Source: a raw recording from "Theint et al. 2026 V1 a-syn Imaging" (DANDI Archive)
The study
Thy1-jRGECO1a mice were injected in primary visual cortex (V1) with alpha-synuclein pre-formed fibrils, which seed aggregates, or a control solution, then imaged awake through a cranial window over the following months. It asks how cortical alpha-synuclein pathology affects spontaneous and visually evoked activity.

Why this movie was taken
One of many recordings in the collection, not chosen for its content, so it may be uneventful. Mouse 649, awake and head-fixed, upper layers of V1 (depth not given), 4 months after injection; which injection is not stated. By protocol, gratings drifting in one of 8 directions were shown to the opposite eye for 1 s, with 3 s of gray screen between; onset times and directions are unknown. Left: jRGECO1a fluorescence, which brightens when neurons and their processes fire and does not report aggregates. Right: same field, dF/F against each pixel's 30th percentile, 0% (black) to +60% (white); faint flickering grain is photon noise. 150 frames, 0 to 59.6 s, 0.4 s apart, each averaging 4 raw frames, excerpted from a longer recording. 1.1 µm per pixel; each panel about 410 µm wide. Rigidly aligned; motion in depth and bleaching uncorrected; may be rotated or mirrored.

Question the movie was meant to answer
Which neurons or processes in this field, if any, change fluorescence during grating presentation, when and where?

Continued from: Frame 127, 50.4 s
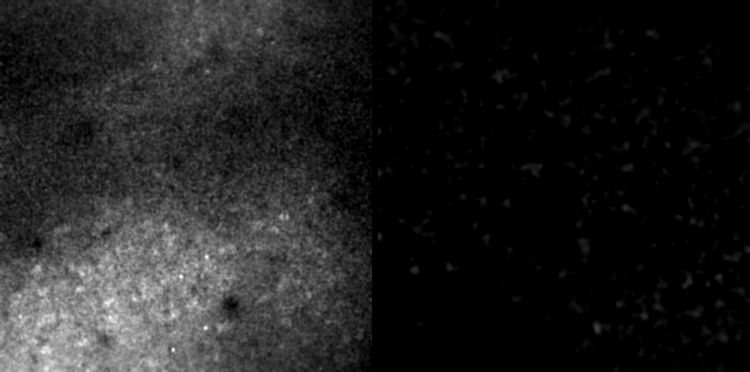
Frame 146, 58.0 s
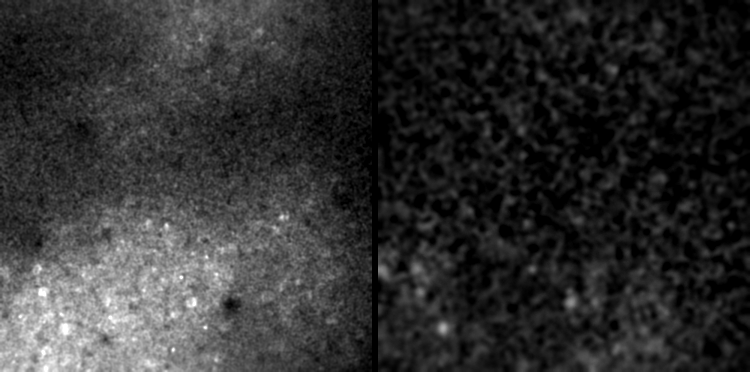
The neuron about 205 µm from the vessel-like gap, the same cell that was active at 40.8 and 42.8 s, probably fires the strongest burst of this interval. Its soma shows nothing at 55.6 s, rises to about +40% at 56.4 s, exceeds +60% at 56.8 s and is near +15% by 57.2 s, a fall as quick as this line's sensor allows. It is slightly raised again at 58.0 s, so a few more spikes are likelier than a slow tail. The neuropil around it barely changes. Other somata fire at lower levels: one about 60 µm from the gap at 54.8 and 56.0-56.4 s, one on the gap's far side at 56.0 s, and the ring-shaped cell of 38.4 s at 57.6-58.0 s, when a soma about 50 µm from the bursting cell joins.

Before this, the neuropil does not stay dark but swings: it is low at 50.4, 51.6 and 52.4-52.8 s, near or above its usual level at 51.2, 52.0 and 53.2-53.6 s, and lowest at 54.4 s. Few cells fire in this stretch. Intermittent network lulls are the likelier cause, because the puncta keep their contrast in the darkest frames; the repeated recovery rules out bleaching alone. The soma about 110 µm from the gap keeps rising slightly near 54 and 58 s.

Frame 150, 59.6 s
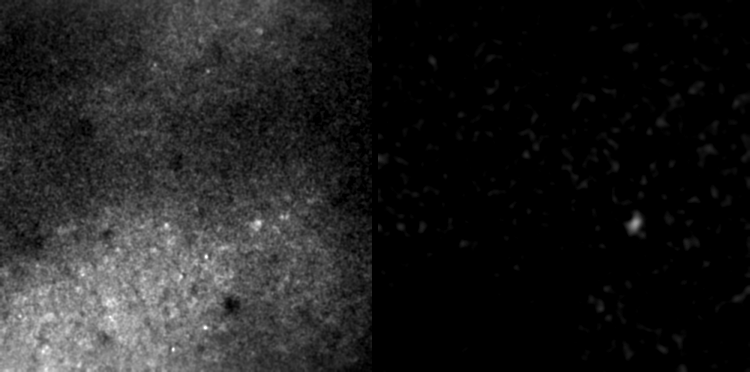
One neuron probably fires as the excerpt ends, while the neuropil falls below baseline. About 95 µm from the vessel-like gap, at the margin of the densely labelled tissue, a soma-sized source shows no signal at 59.2 s and rises to about +30% at 59.6 s; the same site was active at 10.4 s. Its rise against the surrounding fall favours a spike burst, though no decay is recorded to confirm it.

The two somata of 58.0 s have faded by 58.4 s, when the marginal cell of 14.0 and 46.0 s is raised again together with a few sources in the opposite region. The neuropil then darkens at 58.8 s, partly recovers at 59.2 s and darkens again. Swings this fast are within reach of this line's sensor, and the tiny puncta stay bright through them, so depth movement is an unlikely cause.

Overall, this minute shows sparse firing with occasional co-active groups. The soma about 110 µm from the gap rises 1.2-2.8 s into nearly every 4-s cycle, and a few weaker sites share that phase, so a small set of neurons is probably grating-driven. The neuropil as a whole shows no such lock.

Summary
Pyramidal neurons in upper V1 combine visual and local cortical input. When they spike, calcium enters and brightens jRGECO1a, which in Thy1 mice halves within about 0.11-0.18 s (PMC6181368). Through this minute most neurons stayed quiet while a few fired strongly and repeatedly. One soma about 205 µm from the vessel-like gap reached or approached +60% at 0.8, 4.8-5.2, 6.8, 9.2, 31.2, 40.8, 42.8 and 56.8 s. Others burst at 0.0, 28.0 and 36.4-36.8 s. Small groups became active together at 31.2, 36.4, 38.4 and 42.4 s, then followed separate time courses.

The neuropil swung by up to about 12% around its usual level, as in the rises at 16.8, 30.4 and 42.0 s and the dips at 34.8, 39.2 and 54.4 s. Tiny puncta and the tissue's fine structure did not change with these swings, so depth movement or laser drift is unlikely to dominate. They fell as fast as somatic signals, which fits shared neuropil calcium, known to be coherent over at least 200 µm in mouse V1 (PMC5519560). They had less memory from frame to frame than in comparison recordings, so their source is not fully settled.

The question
The movie probably does show grating responses, but in few cells. A soma about 110 µm from the vessel-like gap brightens 1.2-2.8 s into 14 of the 15 4-s cycles, far more regularly than shuffled cycles allow. A marginal soma (strongest at 14.0 and 46.0 s) and some weaker sites share that phase; about 6% of sites are locked, against about 1% expected. Two other grating recordings, one from this mouse a month earlier, lock at the same phase relative to recording start, within about 0.3 s. There, 18-19% of sites lock and the whole neuropil rises by roughly 9-13%; a spontaneous recording from this mouse shows no lock. Here the neuropil shows none (under 1%, within noise). The strongest bursts, including the repeatedly firing soma, do not follow the cycle. Stimulus times would be needed to confirm this and assign directions. Dim tissue could hide responses, and nothing here reveals the injection or its effect.

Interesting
1. Evoked neuropil activity appears much weaker than in the same mouse a month before. Progressing pathology could do this, but so could a different field or depth, poorer expression, arousal or gaze. Confidence is high for the difference between recordings, low for its cause. Test: match fields across months and align to stimulus times, pupil and running, in fibril and control mice.

2. The marginal soma's strong events at 14.0 and 46.0 s lie 32 s, or eight gratings, apart, as would a direction-selective cell if the eight directions repeat in order. With two repeats this is a guess. Test: read the stimulus order and compute tuning over the full recording.

3. Tiny bright puncta stay steady while the neuropil around them varies by about a fifth between its brightest and darkest frames. They could be lysosomal jRGECO1a, which is calcium-unresponsive (PMC4846379) and occurs in these mouse lines (PMC6181368), or lipofuscin. Steadiness is fairly certain; identity is a guess. Test: spectral imaging and LAMP1 staining, plus a calcium-insensitive reference to exclude remaining movement.

